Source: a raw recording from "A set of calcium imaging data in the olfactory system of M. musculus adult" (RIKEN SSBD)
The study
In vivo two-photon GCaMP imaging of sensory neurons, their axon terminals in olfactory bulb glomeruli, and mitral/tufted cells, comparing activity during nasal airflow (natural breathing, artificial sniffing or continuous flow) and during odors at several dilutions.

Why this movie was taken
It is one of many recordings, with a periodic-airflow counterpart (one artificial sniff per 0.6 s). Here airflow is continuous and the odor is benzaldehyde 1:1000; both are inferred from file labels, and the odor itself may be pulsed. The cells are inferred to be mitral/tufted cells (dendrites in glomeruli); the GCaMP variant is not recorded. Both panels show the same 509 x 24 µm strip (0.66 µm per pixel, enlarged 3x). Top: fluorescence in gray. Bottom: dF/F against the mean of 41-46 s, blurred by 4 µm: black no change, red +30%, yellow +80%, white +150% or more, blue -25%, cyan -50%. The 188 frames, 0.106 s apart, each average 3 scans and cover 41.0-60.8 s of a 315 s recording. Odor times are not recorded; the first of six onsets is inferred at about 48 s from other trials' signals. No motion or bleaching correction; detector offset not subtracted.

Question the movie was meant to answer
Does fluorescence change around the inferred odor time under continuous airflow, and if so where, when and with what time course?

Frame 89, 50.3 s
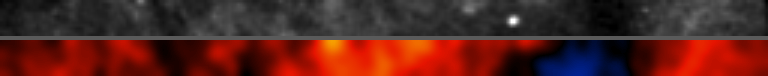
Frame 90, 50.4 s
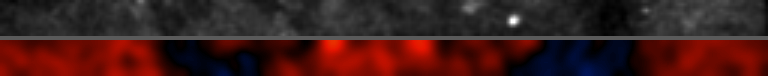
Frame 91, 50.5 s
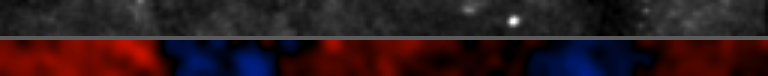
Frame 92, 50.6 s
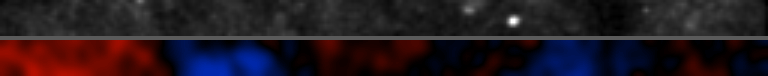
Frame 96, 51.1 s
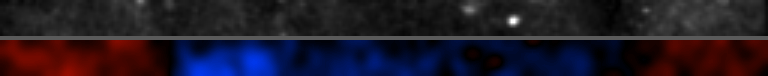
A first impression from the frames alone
A delayed, nearly uniform rise that runs opposite to the responders. Notes: the far end rises about 10% at 49.7 s when the responders dip, returns to its mean during their second surge at 50.0 s, then rises about 16% at 50.3 s as they collapse, fading by about 51.7 s. Frames: the rise fills about 100 µm and stops sharply where the neighbouring tufts become suppressed at 50.5-51.2 s. Being opposite in phase twice is more specific than a single slow late response. Inference: release from lateral inhibition driven by the active glomeruli would give this pattern; an offset response, or an independent late sensory input, could give the final rise but explains the 49.7 s one less easily.

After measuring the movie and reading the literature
Quiet bulb region brightens when its neighbors dim
In one odor presentation, a weakly responding patch of the mouse's first smell-processing center brightened twice as its strong neighbors dimmed; in the one comparison recording only the later brightening recurred, so whether the neighbors were holding it back is untested.

The tests that would decide the cause, five further presentations and sensory terminals at this site, are not available, and the one comparison movie did not show the first bump. What follows concerns one odor presentation.

In it, the far-left 100 µm of the strip runs against its strongly driven neighbours. It rises to about 9% as they fall into a trough at 49.7 s, returns to about 1% as they surge again, climbs to about 15% near 50.4 s as they collapse, and fades over a second or so. The reader's numbers are right. The first bump is about 2.5 times the largest comparable quiet excursion, fills every column bin and row band, and ends at a sharp border. Movement stayed below a pixel. Each frame averages three scans and the colour map is blurred by 4 µm; neither can invert a signal 0.1-0.3 s long, but they can hide shorter lags. Undershoot after bright pixels could produce the small dip during the first surge, since rows with brighter neighbours are darker at the far end. It is too small to make the later bump and dip: the largest surge lowers the zone by 0.12, a third of the fall that separates the two rises.

Release from inhibition is not sufficient. Quiet or suppressed neighbours do not brighten the far end before odor or after 51.6 s, so it needs a late drive of its own. In the main movie, such a drive gated by its neighbours fits better than six-tenths-second pulses with a delay, or a smooth rise, and only with that trial's neighbours at zero lag. These models were chosen afterwards and tested on one response.

The periodic movie weakens the case. The late rise recurs, the bump does not, and there a gate improves nothing, at any lag that mattered in main. A shallower trough, 0.56 of peak against 0.34, would excuse this, but the joint fit then needs the far-end drive to come 0.75 s later while neighbours start about 0.2 s later. Input arriving in late pulses 0.31-0.53 s behind the neighbours would also look opposite in phase. I put gating at 42%, late pulses at 38%, an offset response at 10% and artefact at 10%.

Suppression of late units by early ones is known; the nearest paper opened is PMC12236928. Strong lateral inhibition is also reported to be scarce. What would be new is a late field following a gap in its neighbours' response. Here that rests on one bump in one of two movies, so the observation stands and the cause cannot be told.

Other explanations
1. Late pulsed input of its own, with no inhibition: about 38%. For: far peaks at 49.68 and 50.43 s follow responder peaks by 0.31-0.53 s, and two free pulses fit both movies reasonably (-148.3 and -145.7). A field answering only the later sniff would explain the missing bump in the periodic movie. Against: fits main less well than the gate, and an exact lagged copy fits poorly.
2. Offset response: about 10%. For: the late rise follows responder collapse in 2 of 2 movies. Against: the 49.7 s bump would need a separate offset. Odor-off time is unknown.
3. Recording or processing artefact for the whole pattern: about 10%. Electronic crosstalk remains possible for the small negative dip: during the first surge, rows with brighter responders have a darker far end (r -0.78 in main, -0.57 in the other movie, few independent rows). Against it for the bumps: the largest first surge lowers the far end by only 0.12, whereas the fall from 0.38 to 0.03 is about three times that, and neither rise above baseline occurs with responders below it at first. Motion and noise are unlikely.

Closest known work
Nearest opened: PMC12236928 (passages). Early-activated glomeruli suppress mitral/tufted cells of later ones; responsiveness falls after about 30 ms and stays low for more than 180 ms. Same: late units held down by early ones. Differs: optogenetic probing within sniffs. Left as new, if gating is right: one late field following a gap in its neighbours' activity within one odor response; the passages read do not show that.
PMC11908152 (passages): stronger excitation goes with stronger suppression in other mitral/tufted glomeruli across concentration; not within-response timing.
PMC3610170 (passages): mitral/tufted dynamics with sniffing; cites inverse mitral and granule activity, not this pattern.
PMC6367436 (passages and abstract): strong lateral inhibition is scarce, which counts against gating.
PMC5890244 (one irrelevant passage; abstract): diverse timing among sister cells.
PMC8127944 (opened, no match for the terms).
PMC3578271 (not opened; abstract): juxtaglomerular neurons code odor offset.

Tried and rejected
Rejected for main: inverse copy, single ungated rise (misses the bump by 0.19-0.32 at frames 82-84) and exact lagged copy. Motion: the spot centroid was contaminated by brightening background; high-pass registration replaced it after a failed first run. Standing anti-correlation: not found. Transfer of main's gate to the other movie at the 0.19 s onset shift: R2 0.68 against 0.08 ungated, but with a wrong early bump. First-surge dip: below the lowest quiet five-frame mean in the other movie (-0.129 against -0.077), not in main (-0.082 against -0.109), and possibly crosstalk, so no longer used as evidence of inhibition. A stated lag of 0.42 s for both bumps was wrong; lags range from 0.31 to 0.53 s.

